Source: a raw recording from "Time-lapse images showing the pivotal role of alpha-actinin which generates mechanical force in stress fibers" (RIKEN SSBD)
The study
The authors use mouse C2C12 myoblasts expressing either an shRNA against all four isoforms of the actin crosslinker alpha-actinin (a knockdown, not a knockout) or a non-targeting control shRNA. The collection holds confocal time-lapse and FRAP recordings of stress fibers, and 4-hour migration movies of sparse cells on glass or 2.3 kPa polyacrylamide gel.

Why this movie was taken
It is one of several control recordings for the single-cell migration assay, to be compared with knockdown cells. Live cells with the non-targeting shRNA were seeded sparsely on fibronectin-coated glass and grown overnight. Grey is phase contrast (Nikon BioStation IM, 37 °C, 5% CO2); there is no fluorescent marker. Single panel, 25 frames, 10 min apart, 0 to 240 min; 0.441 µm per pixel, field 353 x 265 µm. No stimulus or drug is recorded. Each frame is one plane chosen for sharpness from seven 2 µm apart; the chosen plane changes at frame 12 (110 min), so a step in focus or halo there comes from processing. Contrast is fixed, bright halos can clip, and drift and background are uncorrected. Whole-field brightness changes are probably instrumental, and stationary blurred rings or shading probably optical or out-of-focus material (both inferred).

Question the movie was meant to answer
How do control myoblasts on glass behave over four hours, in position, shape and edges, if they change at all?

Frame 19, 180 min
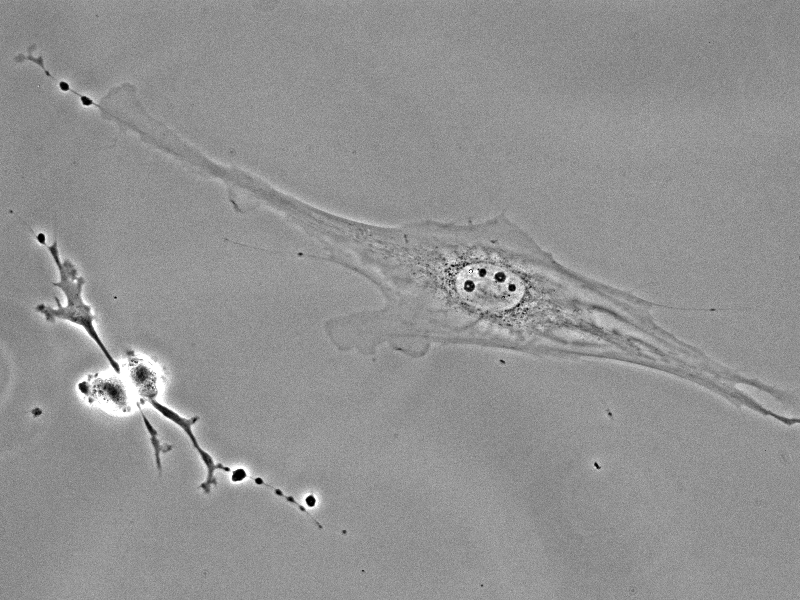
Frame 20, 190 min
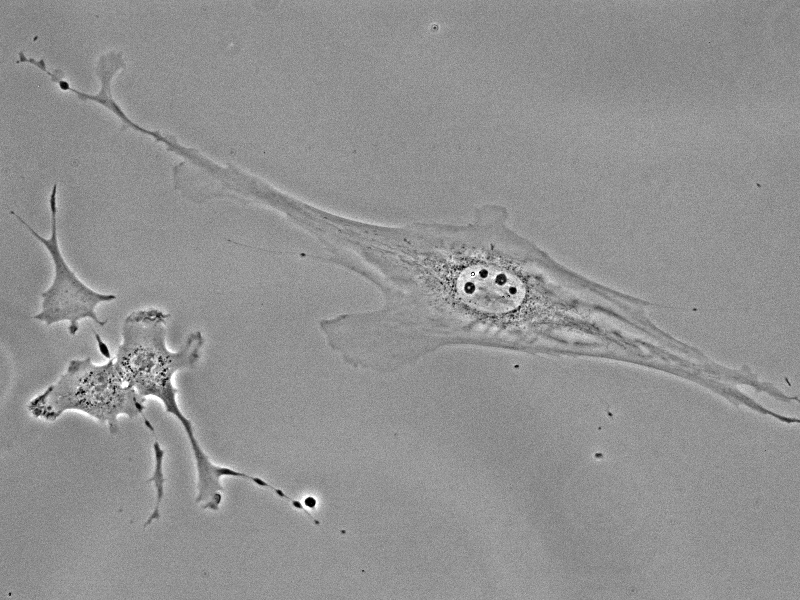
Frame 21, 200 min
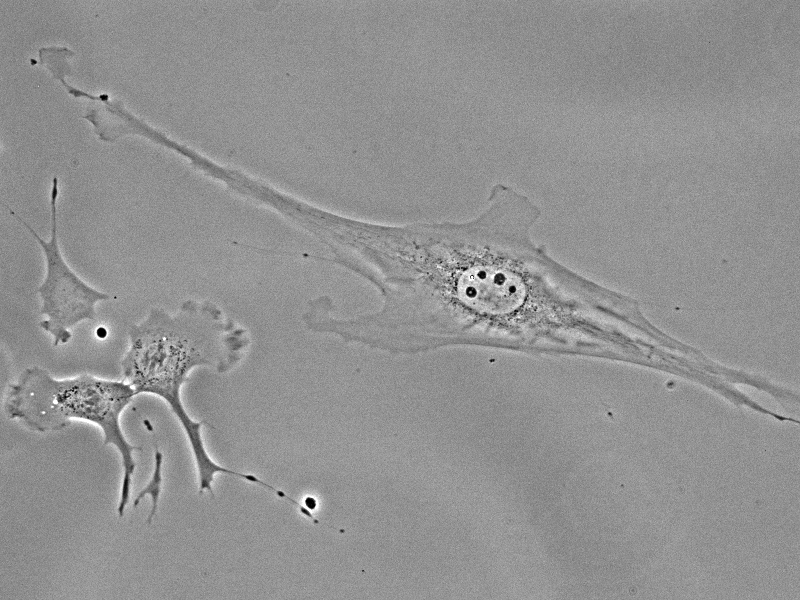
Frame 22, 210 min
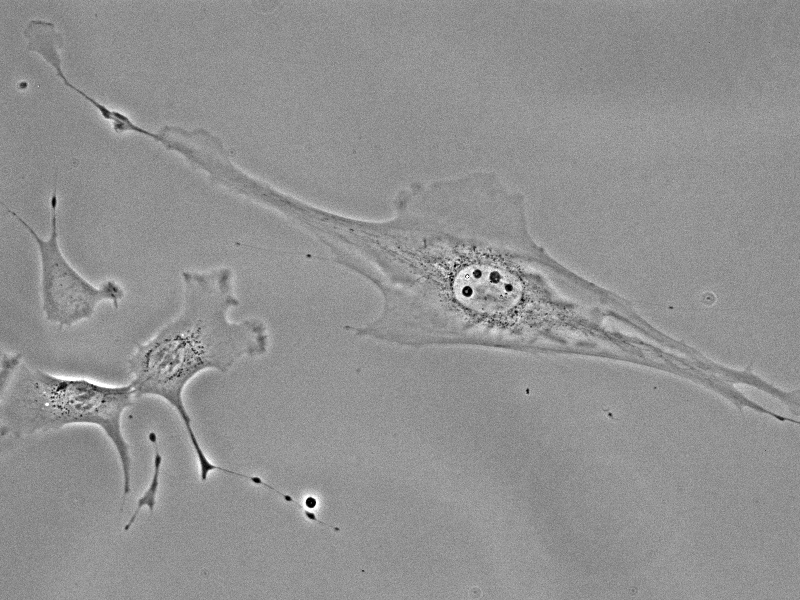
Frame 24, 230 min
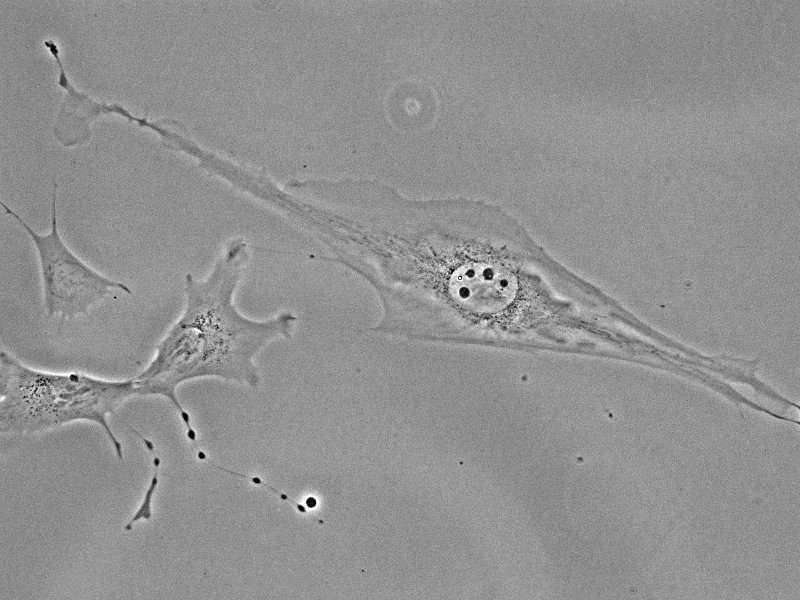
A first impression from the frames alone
One division apparently yields two daughters plus two anucleate pieces, because two processes lie in or near the cleavage plane. Seen: at 180-190 min the upper arm and the middle lower strand both meet the dividing cell at the junction between daughters. By 200 min the upper arm is a separate spread fragment, and the lower strand is separated by an isolated bead and later condenses to a rod. Arms seated away from the junction stay with a daughter for longer. Inference: a furrow running along the tethers leaves processes in the cleavage plane belonging to neither daughter, so the ring or the parting daughters cut them off. The notes treat the two losses separately and do not link them to furrow position.

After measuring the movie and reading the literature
Arms at the division plane become orphan fragments
In the two cell divisions seen, three long arms rooted where the mouse muscle-precursor cell pinched in two were left behind as pieces with no visible nucleus within about 20 minutes, while four arms rooted elsewhere stayed joined to a daughter cell for at least about an hour.

The tests this claim most needs could not be run: many divisions scored blind, membrane and DNA labels, and frames closer than 10 min. What follows rests on two divisions.

A control myoblast on fibronectin glass enters mitosis without withdrawing its long arms. At 170 min it is a partly rounded body with a metaphase plate; at 180 min it is furrowed; from 190 min there are two nucleated daughters. An upper arm and a thin lower strand join the body at the cleft, and both become pieces without a visible nucleus, while a third arm stays with the right daughter. The observation holds. The two lost roots lie 2.3-3.8 and 0.4-0.9 um from the plane of the plate, the kept root about 10 um. The upper piece stays spread to 240 min and the strand becomes a rod. A faint thread reaches the strand at 230 min, so its isolation after 200 min is not secure.

Of five other movies opened, one holds a division, of an alpha-actinin knockdown cell. The arm 3 um from its plate plane is lost: its last thread leads to the cleft at 110 min and is not visible at 120 min. Three other arms, 17-21 um away, stay with a daughter. So 3 of 3 in-plane arms were orphaned within about 20 min of furrowing, and 0 of 4 others. Thickness does not predict the outcome: the thickest control arm was lost.

Evidence against: a first angle, taken from daughter nuclei, did not separate lost from kept arms (32 against 33 deg), and the plate measure was chosen afterwards. Two of the four kept arms shed beads or distal parts 40-70 min after furrowing, so position may set when an arm breaks rather than whether. The strand's thread meets one of the reader's refuting conditions.

Root position and fate are seen; the cause is untested. Isolated beads between fragment and cleft suggest necking as daughters re-spread and leave, not a cut by the ring (inference). The display is a single focal plane, so fine threads could be missed, but it could not create separate spread pieces that persist for 40-120 min; the switch of plane came an hour before the control division.

The nearest paper opened reports Ras-driven severing of retraction fibres in mitosis; others describe protrusions kept through division and basal fibres kept through vertical cleavage. What is left as new is the link between root position and orphaning. The source paper was not found.

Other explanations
1. Ordinary thinning and pearling irrespective of the furrow. For: tips bead off before division (130-150 min); 2 of the 4 kept arms also fail later (the right control arm beads and its distal part separates about 40-50 min after furrowing; the lower-middle knockdown arm sheds a bead about 70 min after); non-dividing cells carry thin beaded processes. Against: root-level loss within about 20 min only in the 3 in-plane arms. 40% as the whole story.
2. Daughters moving apart and abandoning or pulling the arms. For: they migrate in opposite directions and beads are strung across the gap. It overlaps the favoured reading, and 10 min sampling cannot separate them.
3. Pieces still joined by threads too thin or out of focus. For: the strand's thread at 230 min; a knockdown arm looked detached at 100 min and was continuous at 110 min. Against: visible gap and independent shape change. About 5-10% for the upper piece, 15-20% for the strand.
4. An alpha-actinin effect. Against: seen in the non-targeting control. One division per genotype cannot tell whether knockdown changes its frequency.

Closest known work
Nearest: PMC7614879 (opened, passages): retraction fibres guide division and re-spreading; Ras-driven contractility severs them. Same: an adhesive link to a mitotic cell breaks. Differs: thin fibres, no dependence on position relative to the furrow and no spread fragments in the passages read.
PMC5290330 (opened, passages): radial glia keep the basal fibre through a vertical cleavage; others suggest it splits. Same: a process near the cleavage plane. Differs: it is inherited or shared, not orphaned.
PMC7619237 (opened, passages): elongated cells keep protrusions through 'isomorphic' division. Same: incomplete rounding. Differs: no orphan fragment in the passages read.
PMC5674152 (abstract only): retraction fibres break and release migrasomes, small vesicles of migrating cells.
Left as new: the link between an arm's root position relative to the metaphase plate and its becoming an orphan piece, in 2 divisions.

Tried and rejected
Minimal-path continuity test: dominated by cell edges. First area segmentation returned nothing; its replacement under-segments the thin piece and merged the strand with the daughters at 200 min. Nucleus-based angle: lost knockdown arm 32 deg against kept control arm 33 deg, which went against the reading; it mixed frame-10 roots with frame-11 nuclei, so I replaced it with the same-frame metaphase plate in both cells, a choice made after seeing the result. Arm direction instead of root position: no discrimination (75-81 deg for all three control arms). Thickness as cause: not consistent.

